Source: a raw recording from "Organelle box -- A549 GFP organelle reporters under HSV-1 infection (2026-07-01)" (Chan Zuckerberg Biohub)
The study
Live A549 human lung adenocarcinoma cells, each well carrying one GFP-tagged organelle marker, are filmed uninfected or after addition of mCherry-tagged herpes simplex virus 1 (HSV-1) at MOI 3, on a spinning-disk confocal.

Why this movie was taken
It is one of 16 fields from infected well B1; 9 fields from well A1 are the uninfected control with the same marker. The collection pairs organelle reporters with label-free phase, DNA and virus signal. Nobody chose this field for what it shows. Top left: GFP-tagged NPM1 (nucleolus marker), a maximum projection that may not span the cells' whole depth. Top right: phase reconstructed from brightfield, one plane. Bottom left: the virus's mCherry, which fills infected cells, one plane. Bottom right: Hoechst (DNA), one plane. There are 7 frames, at 0, 3, 6, 9, 12, 15 and 18 h after virus was added; 0.351 µm per pixel. Cells can move, divide or detach unseen between frames. Fluorescence is reduced in size, with gamma 0.7 and fixed contrast; the brightest parts can saturate. Bleaching, drift and focus are not corrected. Fields of one well may overlap and are not independent replicates.

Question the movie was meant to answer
Do the NPM1 signal, the nuclei, cell shape and the virus's mCherry change over 18 h after virus is added, and if so when and in which cells?

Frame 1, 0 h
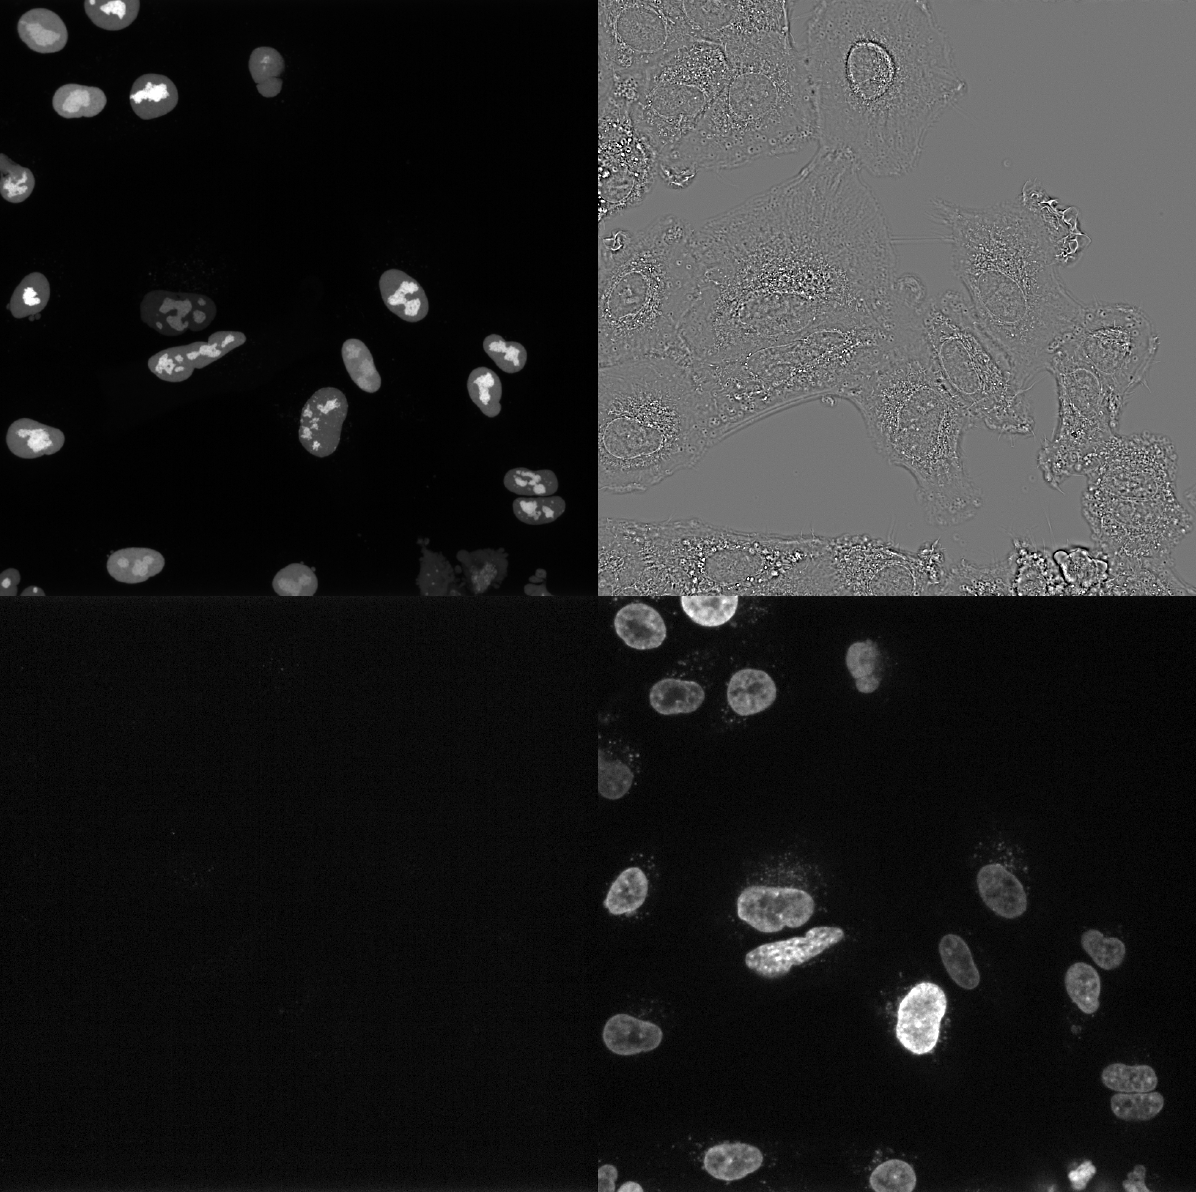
These A549 cells are at their starting state: attached, spread and not yet expressing viral genes at a detectable level. Most nuclei concentrate GFP-NPM1 into one or several irregular, lobed nucleoli, with a weaker nucleoplasmic pool. NPM1 helps build the granular outer region of the nucleolus, where ribosomal subunits are assembled, and it exchanges continually with the nucleoplasm, so its distribution reports on nucleolar organisation. Hoechst shows smooth-edged interphase nuclei with textured chromatin and darker gaps, some matching nucleoli. Phase shows flat cells with granular cytoplasm around the nucleus and broad thin margins, in a sparse, gapped layer.

The cells already differ. Reporter level and nucleolar shape vary, and one large nucleus has much stronger Hoechst signal, perhaps from higher DNA content or dye uptake. At the lower edge, bulky blebbing cells hold compact DNA and NPM1 spread through the cell body. They may be dividing or have just divided, because dividing cells in uninfected fields also release NPM1 from nucleoli into the cytoplasm; dying cells are the alternative. Either way it is too early for the virus to be the cause.

HSV-1 delivers its genome through nuclear pores and replicates in the nucleus, and in other work it redistributes nucleolar proteins, including NPM1 (B23), with help from the viral protein UL24 [PMC3019417]. mCherry is essentially at background, as expected before viral expression. The experiment asks whether nucleolar and nuclear changes follow its appearance, cell by cell.

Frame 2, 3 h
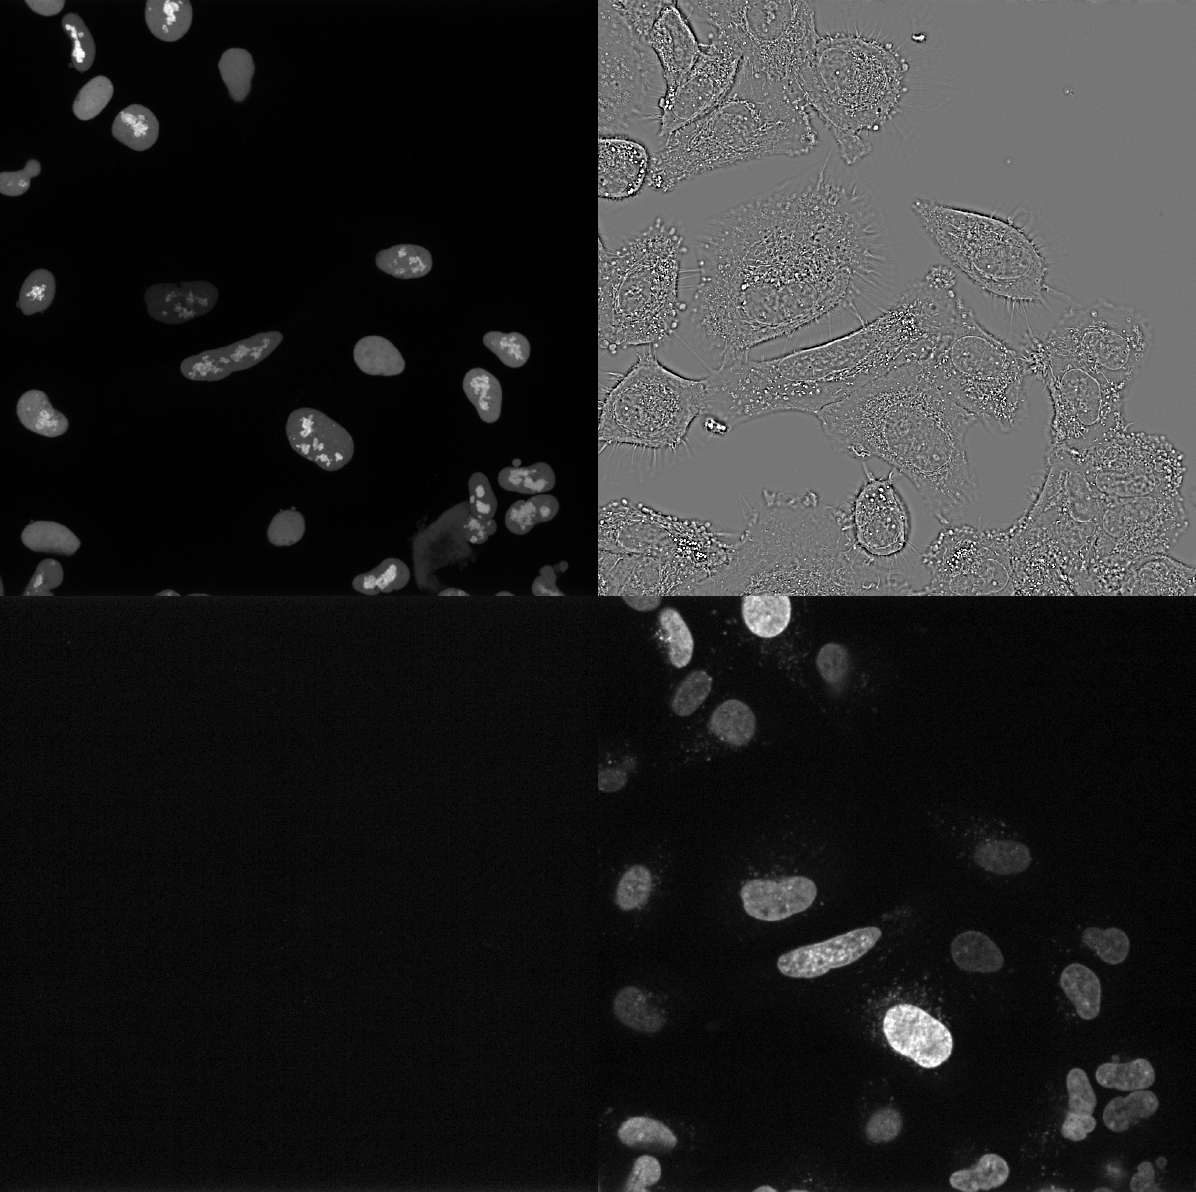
By 3 h NPM1 is leaving nucleoli in some cells, although viral mCherry is still at background. In the upper-right elongated cell, large compact nucleoli have become smaller, scattered pieces. One upper-left nucleus that held a large nucleolus at 0 h is now nearly even, as are the small central nucleus and one near the lower-left edge, whose nucleoli were weaker. About a quarter of the measurable nuclei are now even, against none at 0 h. The two large central nuclei keep many nucleolar clusters, so the response is uneven.

Several cells have also pulled in: the upper-right cell is now spindle-shaped, and spiky retraction fibres line it and the broad central cell. One lower cell has nearly rounded up.

Entry or early viral proteins are probably disturbing nucleoli and adhesion before enough mCherry matures to be seen. In two uninfected fields imaged at the same times, none of 49 nuclei is even at 3 h and most cells stay flat, so light or dye stress alone is a weak explanation. Hoechst looks dimmer and smoother in many nuclei, but bleaching or focus could explain that, so I would not yet call it chromatin remodelling.

At the lower edge, two compact nuclei with nucleoli now sit beside a body filled with diffuse NPM1 and lacking a clear nucleus. A division in an uninfected field leaves a similar pair, so this is probably an unequal division.

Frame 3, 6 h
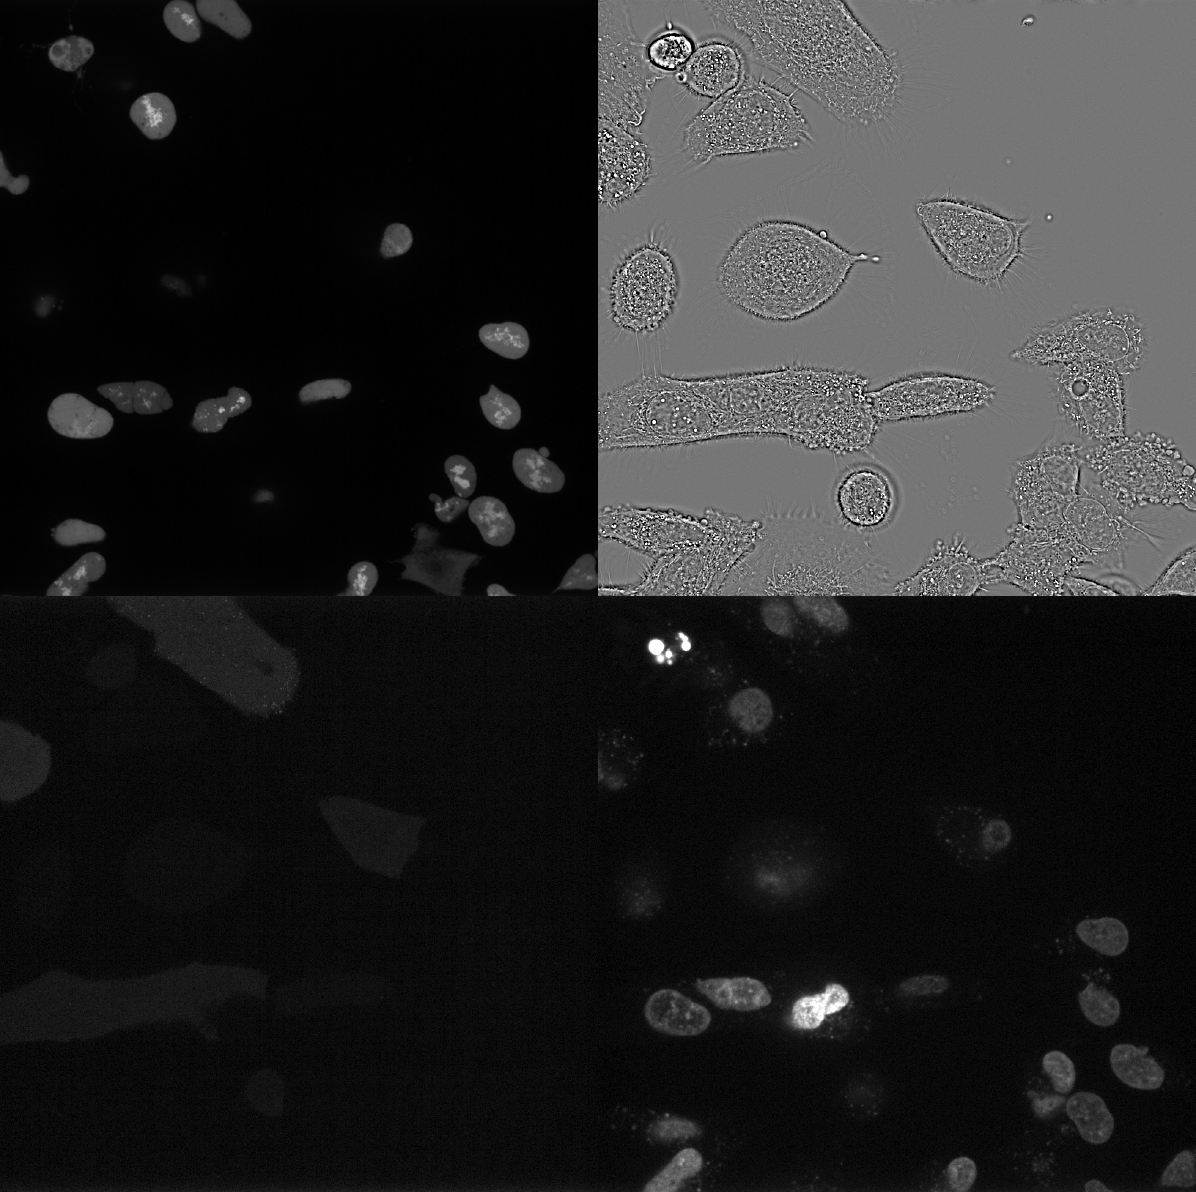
Viral gene expression is now under way, though not in every cell: mCherry first rises above background most strongly in the large top cell and left-edge cell, then in the upper-right cell and the long lower-left body, and faintly in several others, including the slender, central and small rounded cells. In the upper-right cell, the scattered nucleolar pieces seen at 3 h have given way to nearly even NPM1, while its nucleus has shrunk and its Hoechst signal forms a ring around a dark core. Host chromatin is probably being pushed outward by a viral replication compartment, though no viral DNA marker shows this. The left-edge nucleus has also lost its nucleolar focus. In contrast, the lower-right cluster keeps nucleoli and detectable mCherry is absent, which strengthens the viral explanation.

Adhesion is failing too: the broad central cell has rounded, lifting its nucleus out of the Hoechst plane. In the long body, one level of mCherry covers a large nucleus with even NPM1 and a dimmer two-lobed or paired nucleus, where phase showed separate cells at 3 h. This suggests cell fusion, although closely apposed cells could look alike. The strongly Hoechst-stained nucleus is already two-lobed and lies just outside this mCherry, still with NPM1 foci. The slender cell at the end is separate, with weaker mCherry.

One upper-left cell has fragmented, condensed DNA without clear mCherry; it is apparently apoptotic, for an uncertain reason.

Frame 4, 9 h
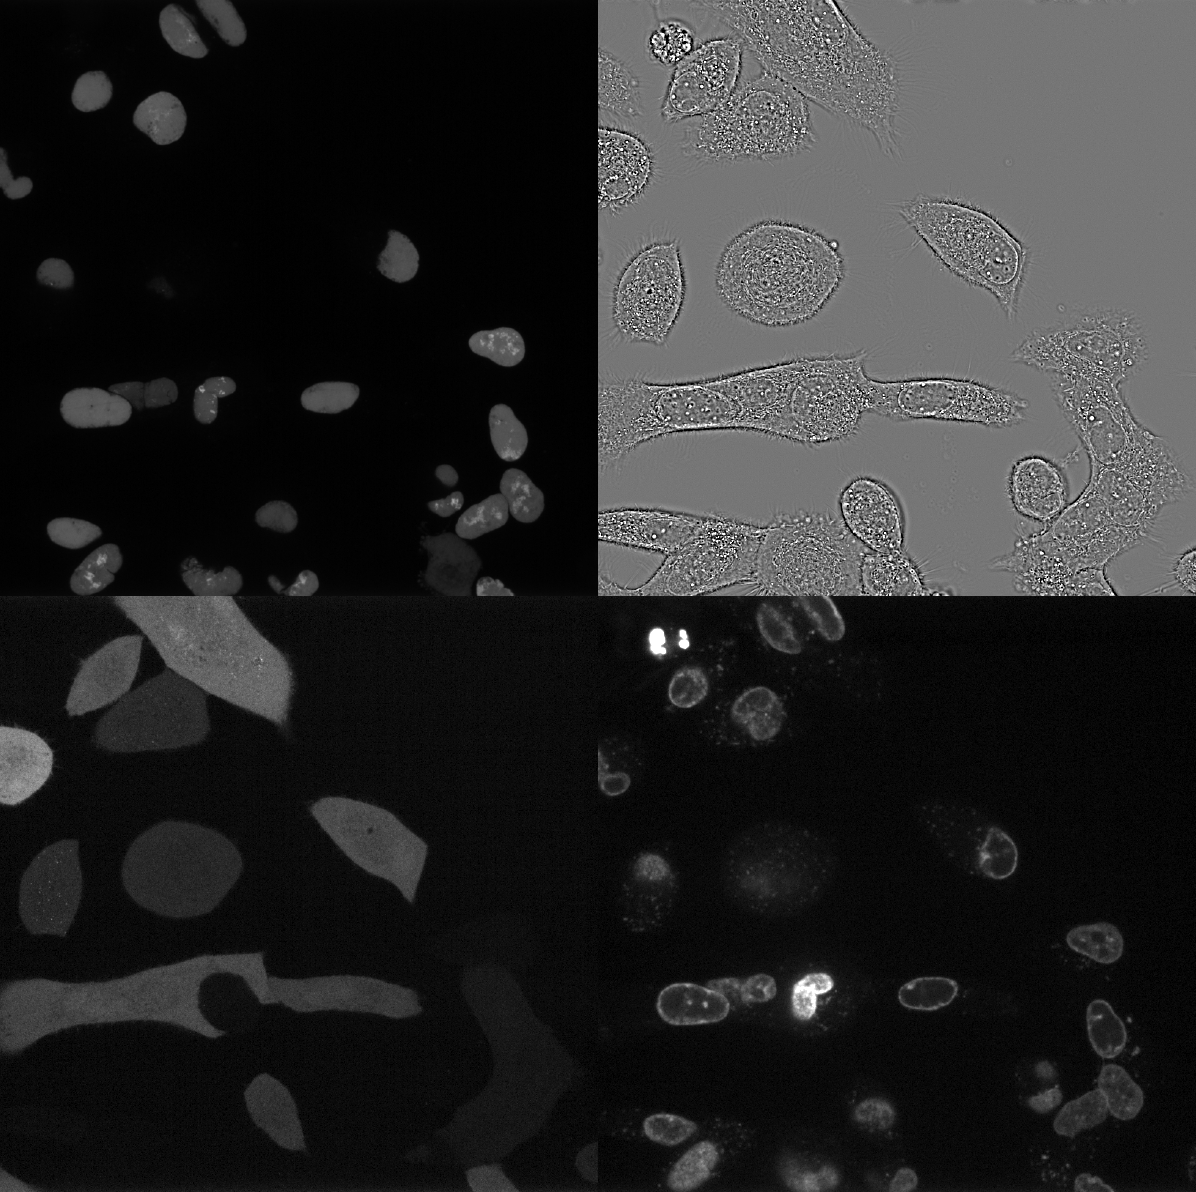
Infection now dominates the upper and left cells: mCherry has risen sharply since 6 h, and marginated chromatin is widespread. Several infected nuclei show Hoechst rims around dark interiors with nearly even NPM1. The upper-right nucleus has re-expanded, roughly doubling its imaged area, consistent with growing viral replication compartments displacing host chromatin, as described in other HSV-1-infected cells [PMC6832731], and nucleolar organisation. The upper-left nucleus, strongly nucleolar at 6 h, retains only NPM1 traces although its mCherry is still weak, so nucleolar loss can precede heavy reporter accumulation.

The lower-right cluster has begun to express mCherry faintly. Three of its nuclei now lie in one almost evenly labelled body with a sharp step to a dimmer neighbour, although phase showed separate cells at 6 h; this again suggests fusion. One of the three has a chromatin rim and mostly diffuse NPM1 while the other two keep nucleoli, as expected if an infected cell had just joined less advanced neighbours, though tight apposition is not excluded. A lower-left nucleus with even NPM1 has only a trace of mCherry above background, so its nucleolar change is well ahead of its reporter.

The long body still shares one mCherry level around its large and paired nuclei, and the strongly Hoechst-stained cell indents it, barely above background and keeping NPM1 foci. Adhesion loss is not uniformly progressive: several rounded cells have elongated again, though the central cell remains round.

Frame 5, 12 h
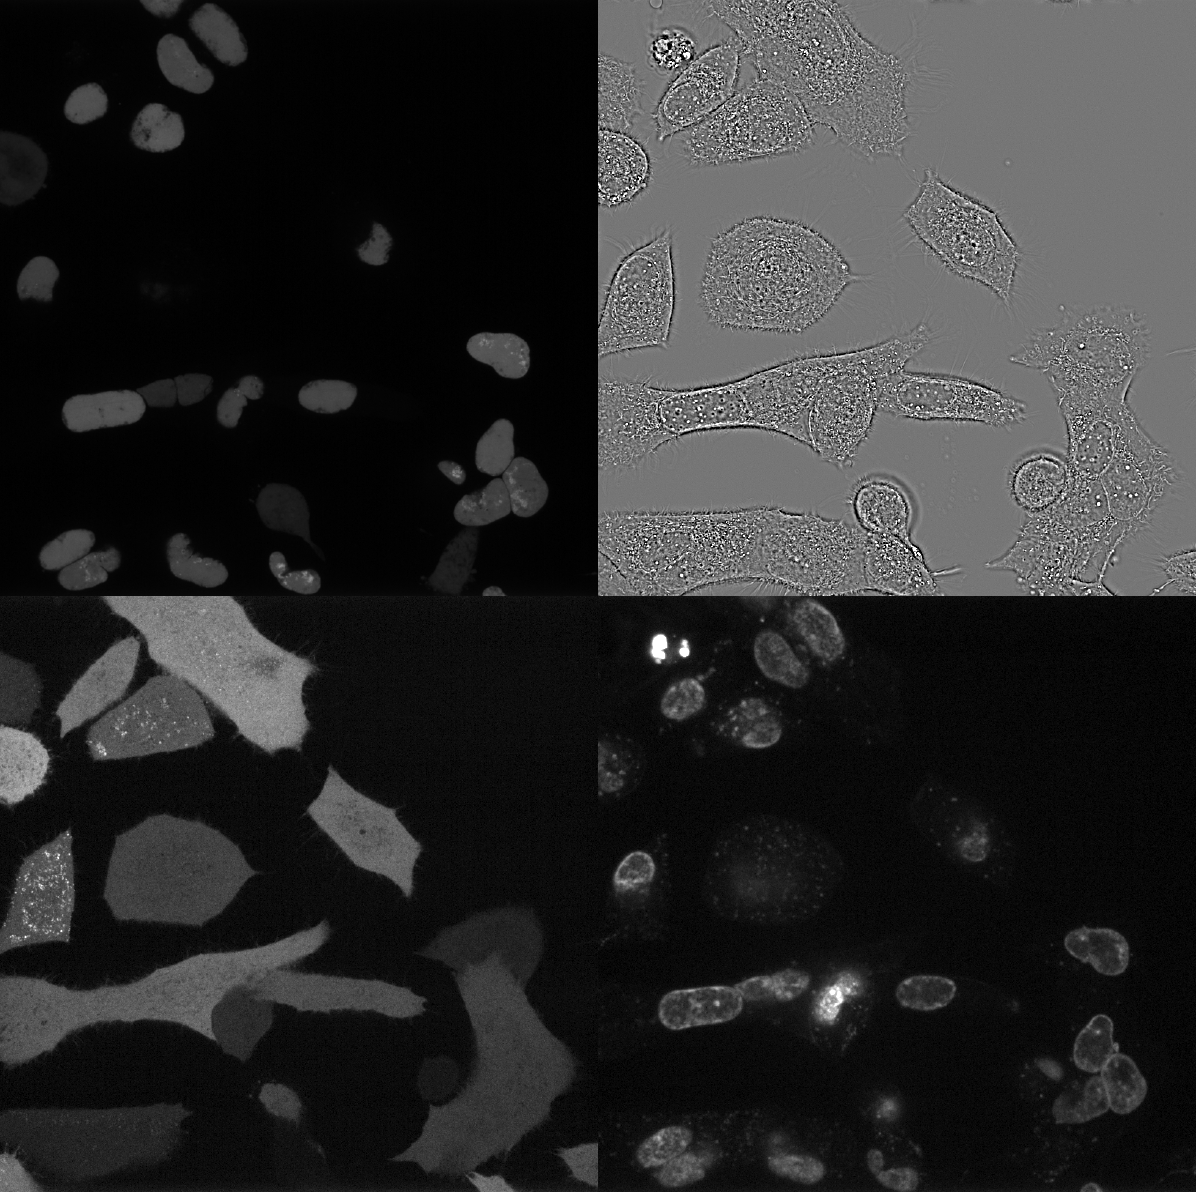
The infection is spreading into the remaining late cells, with nucleolar breakdown following. The lower-right cluster has moved from faint to clear mCherry, and its nuclei retain only reduced NPM1 remnants, most inside Hoechst rims. The strongly Hoechst-stained cell, barely above background at 9 h, now expresses weakly as its NPM1 foci fade. The lower-left cell whose nucleus already had even NPM1 rises from a trace to clear mCherry, confirming that its early nucleolar change was infection running ahead of the reporter. Its mCherry is now level around two adjacent nuclei. Another lower nucleus loses most of its foci while mCherry remains unclear.

In the bright left-edge cell and one lower rounded cell, NPM1 now fills much of the cell body. Without visible mitotic chromosomes, this suggests failing nuclear containment. A trace of NPM1 also appears in the slender cell's cytoplasm while its nucleus stays bright, perhaps the start of the same failure. In the upper-right cell NPM1 occupies a smaller, notched part of the nucleus. Its Hoechst is blurred and phase still shows an oval nuclear outline, so displacement by chromatin or a nucleus partly out of focus is more likely than true shrinkage.

Two left-side cells accumulate mCherry puncta, perhaps vesicles or degradative compartments. The round central cell has respread into an angular shape, so adhesion remains partly reversible despite rising viral expression.

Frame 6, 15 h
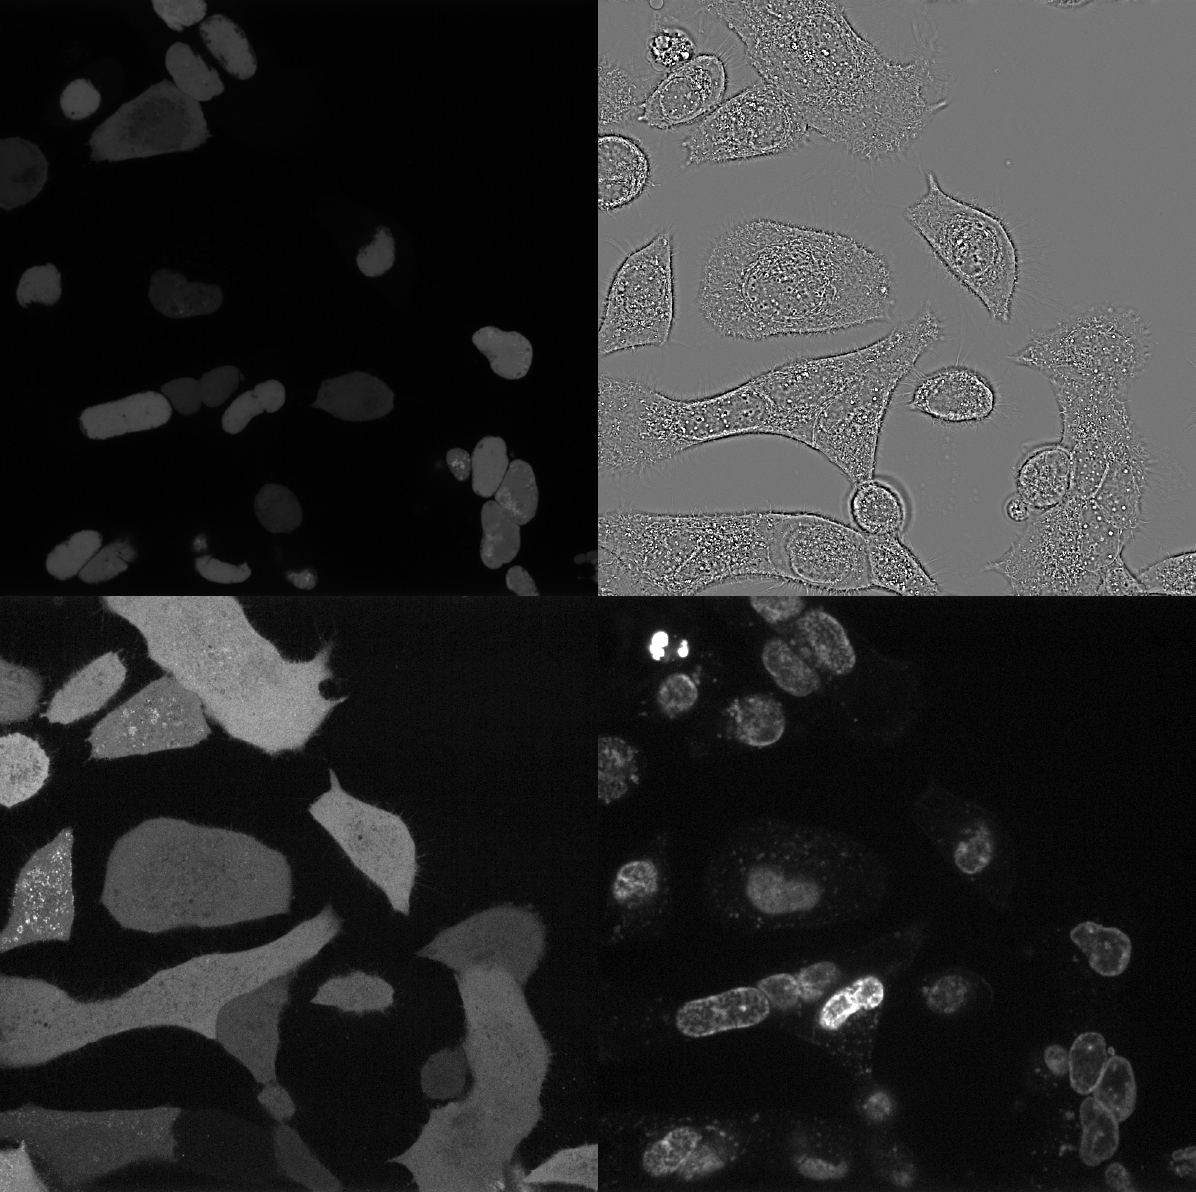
Nuclear containment of NPM1 is now failing in more infected cells, one cell at a time and usually within a single 3-h interval. In the upper-left cell with mCherry puncta, NPM1 was nuclear at 12 h but now fills the cell body, leaving a darker nucleus. In the slender cell beside the strongly Hoechst-stained one, where only a trace was cytoplasmic at 12 h, NPM1 has spread through the body as the cell retracts and its sharp chromatin rim fades. Both keep a Hoechst-stained nucleus and cytoplasmic mCherry, so the envelope has probably become leaky, or nuclear retention has failed, before the plasma membrane ruptures. Impaired nuclear pores and envelope are known from HSV-1 infection in other cells [PMC6584977]. The punctate left-edge cell still holds NPM1 in its nucleus, so puncta do not predict leakage.

Late cells keep progressing. The strongly Hoechst-stained nucleus now has marginated chromatin and nearly even NPM1. The lower cell that lost most of its foci by 12 h now shows faint mCherry, again placing nucleolar loss first. The central cell spreads further, its nucleus back in focus with faint, mostly even NPM1.

